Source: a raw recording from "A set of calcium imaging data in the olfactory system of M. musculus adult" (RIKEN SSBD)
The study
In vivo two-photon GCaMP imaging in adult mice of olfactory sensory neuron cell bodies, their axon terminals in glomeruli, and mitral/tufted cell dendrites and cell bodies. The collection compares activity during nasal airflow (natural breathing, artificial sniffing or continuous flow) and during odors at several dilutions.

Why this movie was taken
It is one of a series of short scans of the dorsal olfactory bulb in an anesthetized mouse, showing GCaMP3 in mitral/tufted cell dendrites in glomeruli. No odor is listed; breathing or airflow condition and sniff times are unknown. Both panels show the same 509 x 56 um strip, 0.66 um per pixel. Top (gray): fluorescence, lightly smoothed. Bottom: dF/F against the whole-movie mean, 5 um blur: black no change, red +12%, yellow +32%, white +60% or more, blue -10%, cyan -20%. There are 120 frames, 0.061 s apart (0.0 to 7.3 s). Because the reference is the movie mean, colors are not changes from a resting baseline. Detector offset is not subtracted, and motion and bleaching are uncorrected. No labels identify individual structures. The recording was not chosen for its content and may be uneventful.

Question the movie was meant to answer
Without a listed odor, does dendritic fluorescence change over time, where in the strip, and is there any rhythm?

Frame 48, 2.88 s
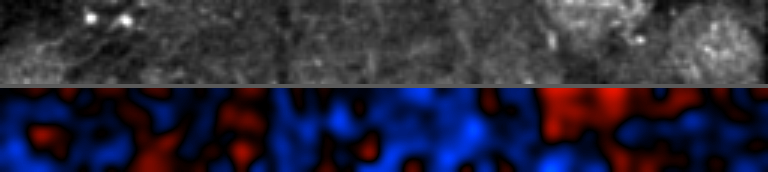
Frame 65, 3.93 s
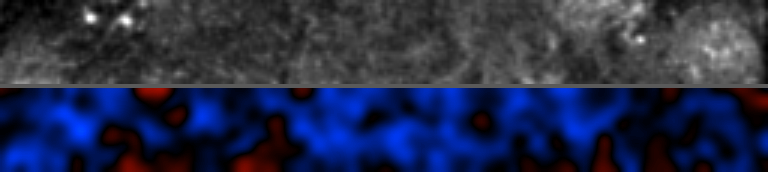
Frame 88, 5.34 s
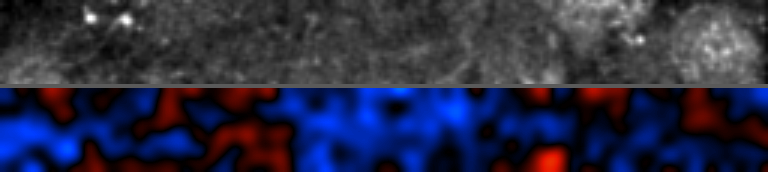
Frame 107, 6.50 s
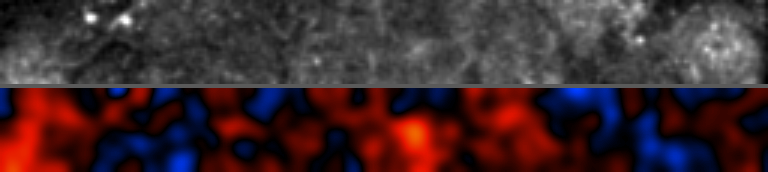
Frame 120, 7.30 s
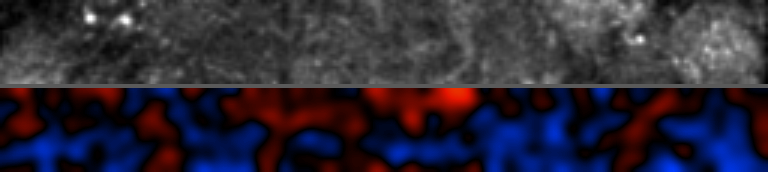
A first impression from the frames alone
A sparse glomerulus-wide transient outside the regular beat, coinciding once with its neighbour. The probable glomerulus shows no steady 0.35 s beat, yet brightens as a unit to about 9% above its mean at 4.11-4.17 s and decays over roughly 0.3 s, with smaller events at 1.84, 4.84 and 6.93 s. At 4.17 s the edge-cut domain is also bright, although the two usually behave independently. The fast rise, slower decay and confinement to the outline suit GCaMP3 in tufts. Inference: an intermittent synchronous burst of mitral/tufted cells or a threshold-like response to some sniffs, occasionally shared by neighbours. One joint event may be chance.

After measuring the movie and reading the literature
One glomerulus flares sparsely amid rhythmic neighbours
In one 7-second recording from an anesthetized mouse with no listed odor, one smell-processing unit brightened clearly four times, with no detectable link to the roughly 3-per-second (probably breathing) rhythm of its neighbours, but four or five flares are too few to rule out a loose link.

What cannot be tested comes first: there is no sniff trace, no static label, no axon-terminal image and only 7.3 s, so the cause of these flares is open.

In this strip several glomerulus-like domains keep different time. The left and middle domains pulse every 0.35 s (2.9 Hz), probably breathing (inference). The round structure at the right stays near its mean and flares a few times.

The largest flare is as the first reader described. Mean dF/F climbs from -2% at 3.93 s to +9-10% at 4.11-4.17 s and returns near zero by about 4.4 s. The 11.6% step is the largest in the movie, about ten times frame noise, though 3.3 robust SD of the structure's own fluctuations. It is mostly bounded by the outline and registration is steady. The left half changes about twice as much as the right, and a surrounding ring rises 3.8%. Upward steps at 1.84, 4.11, 4.84 and 6.93 s exceed every downward step; a fifth at 6.38 s does not.

Two corrections matter. The edge-cut neighbour is not independent of the beat: its 12 onsets share one phase (R 0.94), and its 4.17 s brightening is in its normal slot. Joint onsets are three of five, not one; chance predicts 1.5 (p 0.10; exact-frame p 0.05, uncorrected). Coupling is not shown.

Is it off the beat? Onsets show no phase preference with three different reference domains (p 0.64-0.79). Simulation says five events would reveal tight locking 94% of the time, but moderate locking only half the time and loose locking one time in five. The four safe events alone give R 0.52-0.62 (p 0.21-0.34). So tight locking is disfavoured and loose, occasional answers to a breath remain plausible.

In movies 61 and 50, six of seven domains followed a beat measured outside themselves; the seventh had three events. The pattern is therefore seen clearly in one glomerulus only.

It is biologically unsurprising. Under anesthesia without odor, 67.5% of tufted but only 17.8% of mitral cells were significantly sniff-locked by imaging (PMC7378796); a third of rat mitral/tufted cells showed a slow oscillation (PMC3432043); basal activity differs between glomeruli (PMC13116878). The probable source, Iwata et al. 2017, could not be read and may plot similar traces. I judge this a genuine sparse glomerular event, one example of a known kind. Long recordings with a sniff trace and axon imaging of this glomerulus would decide between occasional sniff responses and an internal burst.

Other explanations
1. Threshold-like response to occasional sniffs (about 30%): for, onsets at 4.84 and 6.93 s fall on the neighbour's onset frame and 4.11 s within one frame; against, 1.84 s (and the unsafe 6.38 s) lie 110-158 degrees away. One frame is about 63 degrees.
2. Burst generated inside the glomerulus, independent of breathing (about 15%): for, quadrants rise together and phase tests are null; against, amplitudes are graded and no axon data exist. Sparse unlocked sensory drive would look the same.
3. A few cells dominating the left half (about 30%, overlaps 1 and 2): for, about 2:1 left-right asymmetry; against, quadrants covary.
4. Motion, focus or laser change (<5%): strip mostly flat, registration steady; axial shift not measured and no static label.
5. Noise or display scaling (<2% for the main event): about ten times frame noise, in both panels.
6. Out-of-focus neuropil (contributes, perhaps 10%): ring rises 3.8%.

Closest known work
Nearest opened: PMC7378796 (passages): baseline sniff-locking without odor in anesthetized mice; 67.5% of tufted and 17.8% of mitral cells significantly locked by GCaMP6f. Same: many output units lack detectable locking. Differs: cell bodies, inhalation averages; no single glomerular events in the passages read. Left as new: only one example at the glomerular tuft level beside locked neighbours.
PMC13116878 (opened, passages): glomerulus-specific basal activity, generally reduced by anesthesia, driven by OSN spiking, airflow and cholinergic input. Differs: mean levels, not transients.
PMC6597857 (opened, passages): clean-air responses in 9.5% of superficial tufted and 0 of 89 mitral cells. Differs: cells, artificial inhalation.
PMC3432043 (opened, passages): 33.3% of rat mitral/tufted cells show a slow oscillation without odor. Differs: single-cell recording.
PMC3610170 (opened, passages): odor responses sniff-locked under anesthesia; no ongoing single-glomerulus events in passages read.
Carlson 2000 and Hayar 2004: reference lists only; not openable (the id tried for Hayar was a guess).

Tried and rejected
Rejected as cause: lateral motion, repeated frames, display scaling, global brightness change.
Went against the reading: equal numbers of upward and downward steps in the glomerulus (5 vs 5), resolved only by size for 4 of 5; bright spots 13 vs 11 steps, so single small steps are unsafe; contrast only 3.3 robust SD of own fluctuations; ring rise; left-right asymmetry; four-event R 0.52-0.62; low power for loose locking; exact-frame coincidence p 0.05; whole-beat-shift null gave up to 5 joint events. In movie 50 A onset locking fell from R 0.75 to 0.55 once the domain was excluded from its own reference.
Onset threshold sweep 2.5-6%: p 0.24-0.65.
Could processing produce it? The movie-mean reference shifts the baseline and can create apparent blue dips, but not a step within 2-3 frames; the 5 um blur spreads edges a little; no temporal averaging or projection was described. A 7.3 s excerpt makes sparse events look rarer or more irregular than they may be.

